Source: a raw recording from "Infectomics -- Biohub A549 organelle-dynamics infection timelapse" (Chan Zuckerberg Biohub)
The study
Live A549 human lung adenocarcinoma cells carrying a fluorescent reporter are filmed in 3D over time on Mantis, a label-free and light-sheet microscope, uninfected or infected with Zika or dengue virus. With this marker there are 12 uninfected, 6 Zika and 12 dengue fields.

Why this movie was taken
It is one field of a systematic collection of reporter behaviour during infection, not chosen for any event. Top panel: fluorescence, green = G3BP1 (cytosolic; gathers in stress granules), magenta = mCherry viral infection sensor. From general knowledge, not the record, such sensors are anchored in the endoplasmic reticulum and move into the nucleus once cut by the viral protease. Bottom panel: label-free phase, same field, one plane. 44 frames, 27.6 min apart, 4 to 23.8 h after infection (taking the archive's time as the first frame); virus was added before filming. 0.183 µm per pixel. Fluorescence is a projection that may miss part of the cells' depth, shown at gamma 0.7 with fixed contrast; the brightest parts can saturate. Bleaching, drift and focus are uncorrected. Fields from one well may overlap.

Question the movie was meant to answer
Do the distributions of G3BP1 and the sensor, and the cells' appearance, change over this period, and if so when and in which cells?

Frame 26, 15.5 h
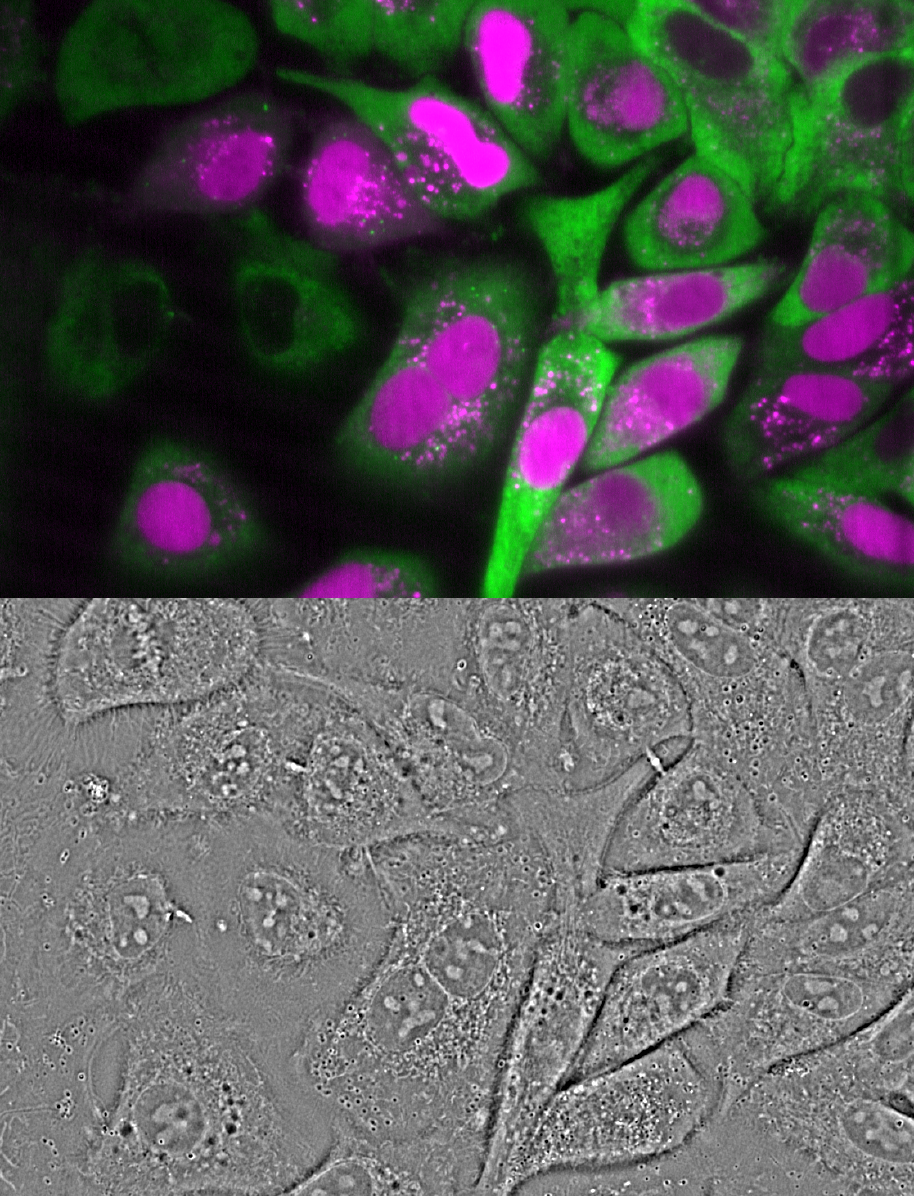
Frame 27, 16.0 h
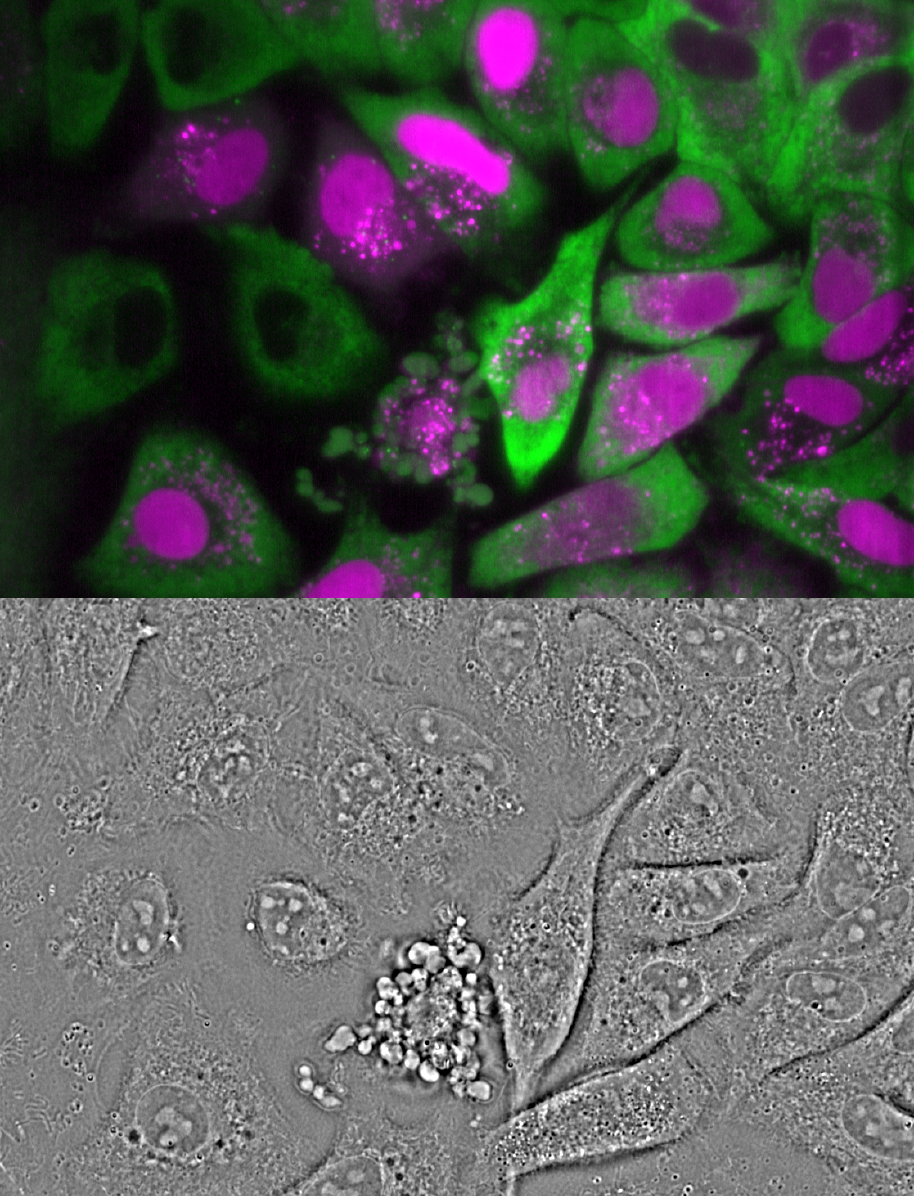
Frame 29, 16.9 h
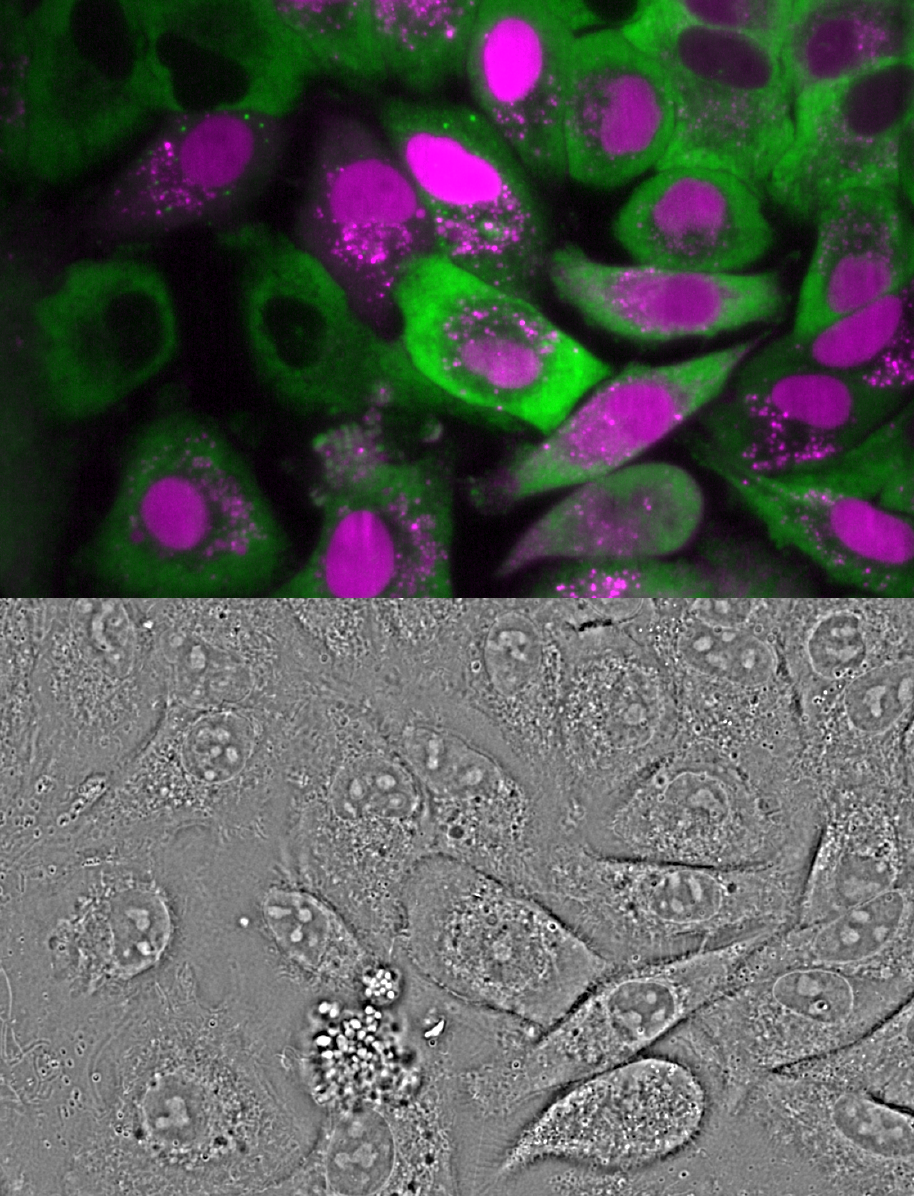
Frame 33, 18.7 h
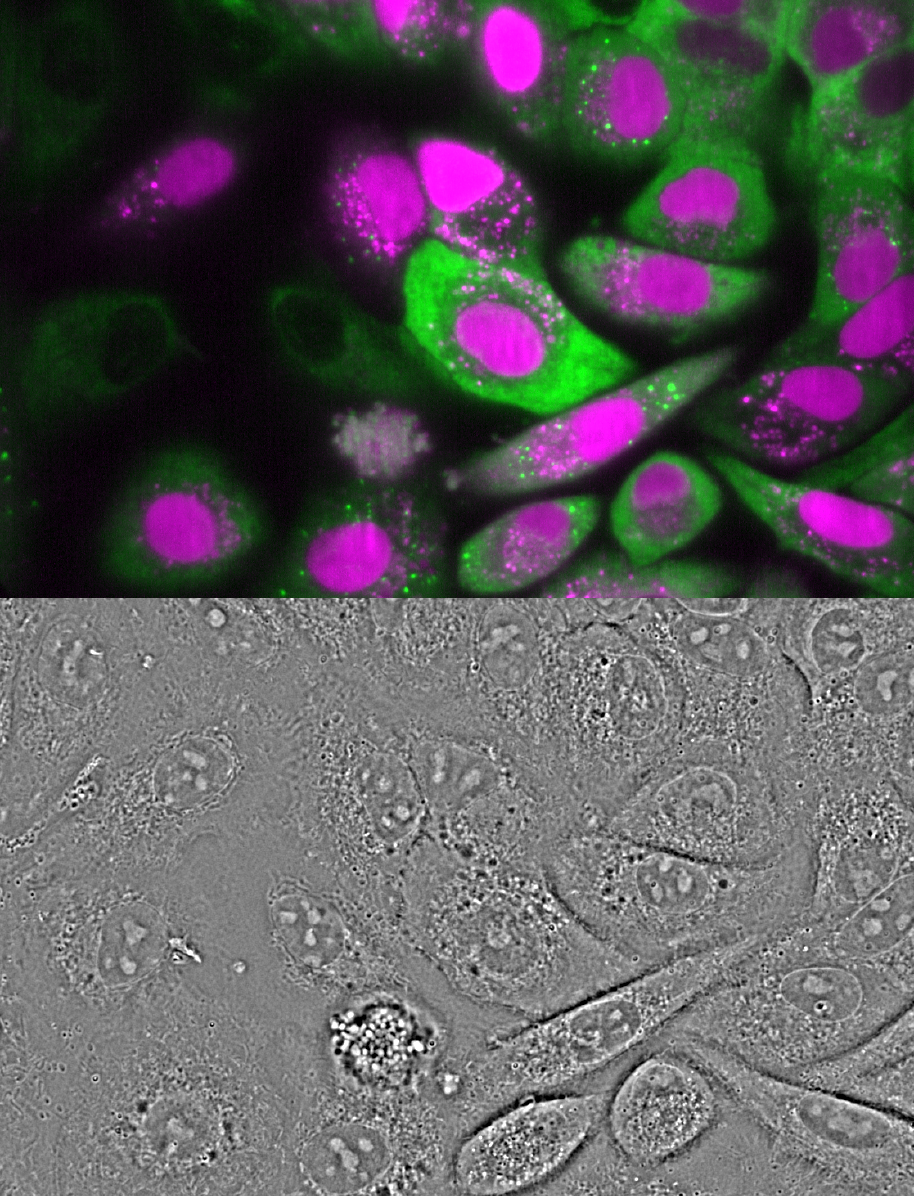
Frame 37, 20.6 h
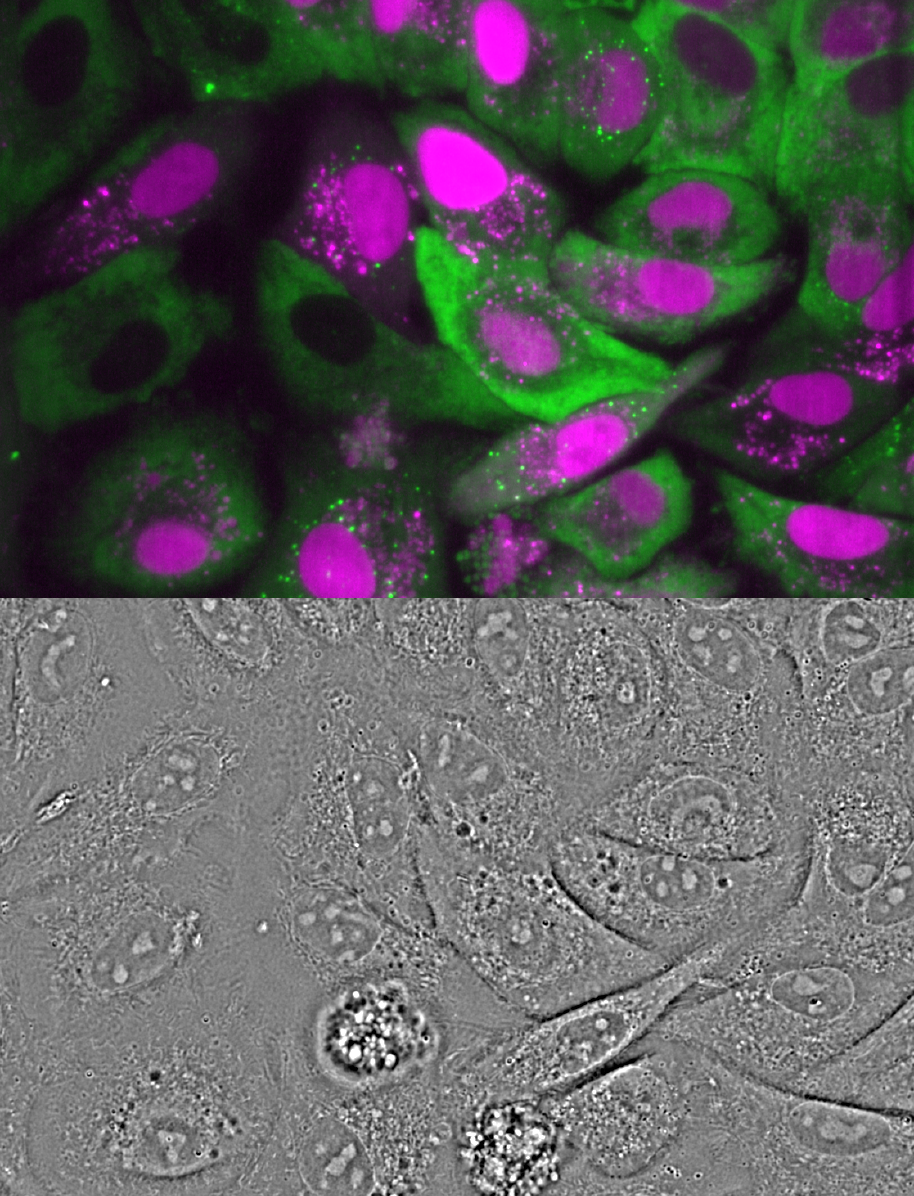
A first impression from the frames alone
G3BP1 granules form in one sister at a time, so daughters of the same mother respond differently to stress. Seen: the spindle cell makes granules from 17.8 h and keeps them, while its sister makes none. One teardrop daughter has granules by 18.7 h and dies at 19.7 h, while its sister stays smooth and spreads. The rounded crowd cell has granules from 17.4 h and loses them by 22.4 h, just as its sister begins. Sisters share recent infection history, genotype and most cytoplasm, so multiplicity alone does not easily explain this. Inference: unequal partitioning of viral RNA, replication membranes, PKR or eIF2alpha phosphatase at division, or a bistable translation switch, could set the response. Three pairs are few, and depth shifts could hide granules.

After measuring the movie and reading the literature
Dengue-infected sister cells often differ in granule timing
In 6 of 10 sister pairs from dengue-infected cultures, the two daughters began clumping the stress protein G3BP1 more than 1.4 hours apart or only one was seen to do so, which is no more mismatch than random pairing of the same cells gives.

When a dengue-infected cell divides, do its daughters make G3BP1 granules together? The tests that would settle this, full-depth stacks, all twelve dengue fields scored blind, and stains for dsRNA and phospho-eIF2alpha, could not be run here.

The first reader's three pairs hold up, 3 of 3. The spindle daughter goes from none to 9-18 strong granules at frame 31 and keeps them; its sister never scores one. The crowd cell is granular from frame 30 and mostly clear by about 40; its sister starts at 41. One teardrop daughter is granular for two frames, then dies, while its sister stays smooth. The single uninfected field opened shows no granule-bearing cells.

The projection could distort this. Its depth changes between frames, crowd-cell counts halve and recover with it, and the spindle's sister shows a few weak blobs mainly in such frames. The spindle pair differs in both kinds of frame, so focus is an unlikely sole cause, but hidden granules remain possible.

'One sister at a time' is not a rule. In C4_000000 two sisters born at frame 24 are both full of granules by frames 38-44. In C2_000001 two sisters start in the same frame, and a C2_002001 pair starts two frames apart. Over five fields, 6 of 10 scoreable pairs are more than three frames apart or have one sister not seen to form granules; 4 of 10 start within three.

Do sisters differ more, or less, than unrelated cells? Mean difference is 6.8 frames against 6.5 for random pairs (range 4.2-8.2). Neither likeness nor unlikeness is detected. Subsets point both ways: the other movies alone lean to likeness (P=0.12), adding two weak pairs leans to unlikeness (P=0.17). Selection for pairs with at least one granular sister also favours mismatch. Ten hand-scored pairs from two wells, censored by death and the end of filming, cannot show independence.

A simple account is that granules pulse: three cells followed turned them off again, and one of these turned them back on, so two cells with similar tendencies are often caught in opposite states. Unequal inheritance of virus or regulators is not needed, but it is untested and not excluded.

The nearest paper I opened, a review (PMC7552005), describes stochastic on-off granules under PKR and GADD34 in other RNA virus infections. A dengue paper (PMC5225315) recalls few sporadic oscillating granules in Huh7 cells and then detects none. Neither showed sister cells in the passages read. The record has no paper. What is left as new is only the small lineage comparison.

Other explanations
1. Unequal partition at division of viral RNA, membranes or stress regulators (first reader). For: spindle daughter positive for 14 frames while its sister has no strong blob; all 3 main pairs out of step. Against: not needed, as sisters differ no more than random pairs, and single cells pulse. Untested: nothing here marks viral RNA or regulators. About 20%.
2. Inherited program with timing jitter. For: 4 of 10 pairs start within 3 frames; other movies alone lean this way (P=0.12). Against: differences of 11 and 13 frames, and no pooled excess of likeness. About 13%.
3. Depth or focus hides granules in one sister. For: the projection may not span the cell, counts change with focus in the crowd cell, and the lower stacked cell's few weak blobs peak in dark-background frames. Against: the spindle and its sister keep their difference in both kinds of frame. About 6% as main cause; it can shift single onsets and cannot be excluded without full stacks.
4. Bleed-through of red puncta. Against: red-dominated blobs were rejected, and C2 cells that appear to lack the sensor show the same granules. About 1%.

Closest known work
- PMC7552005 (review, opened, passages read), the nearest. Same: recurring granule assembly and disassembly in virus infection (HCV, Newcastle disease, Sendai), called stochastic and controlled by PKR against GADD34. Differs: no sister cells and no dengue oscillation in the passages. What is left as new: a small sister-versus-random comparison of granule onset in dengue-infected A549.
- PMC5225315 (Roth 2017, opened, passages read). Same: dengue; says the authors earlier saw few sporadically oscillating granules in dengue-infected Huh7. Differs: none detected there by eIF3B; here G3BP1-reporter granules in A549; no lineage.
- PMC3873964 (Ruggieri 2012, not opened; cited): oscillating granules on virus infection.
- PMC13497286 (2026, opened, passages read). Same: G3BP1 live imaging in infection. Differs: coronavirus and alphavirus, population means; no sister or daughter analysis in the passages returned.
- PMC8402812, PMC12197577 (not opened, abstract openings only): infection variability; flavivirus live imaging.
No paper on sister-cell granule concordance in infection appeared, but the search covers only titles and abstracts of open papers.

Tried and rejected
- First blob detector marked cell edges; replaced. The whole-movie counts meant to print in a check did not appear; counts come from checks.
- 'Granules in one sister at a time' as a rule: rejected, both sisters granular at once in 3 pairs of other movies.
- 'Sisters differ more than chance': not supported (P=0.44; 0.17 with two weak pairs added).
- 'Sisters agree more than chance': not supported (P=0.63; 0.12 in other movies alone).
- Test limits: pairs needed at least one granule-forming sister, which favours mismatch; never-forming cells and the one early death were set to frame 45; pooled shuffling mixes movies.
- Left out: main bright-sensor pair (few granules at frame 29, sister none) and an uncertain C2_002001 pair, used only in a sensitivity run; granule-free pairs, low-G3BP1 pairs that could not be scored (one may have faint granules in both), and an early pair that fused and died.
- Onsets in other movies were scored by eye from montages, unblinded.
- Could not be run here: full-depth stacks, all 12 dengue fields, and phospho-eIF2alpha or dsRNA stains.

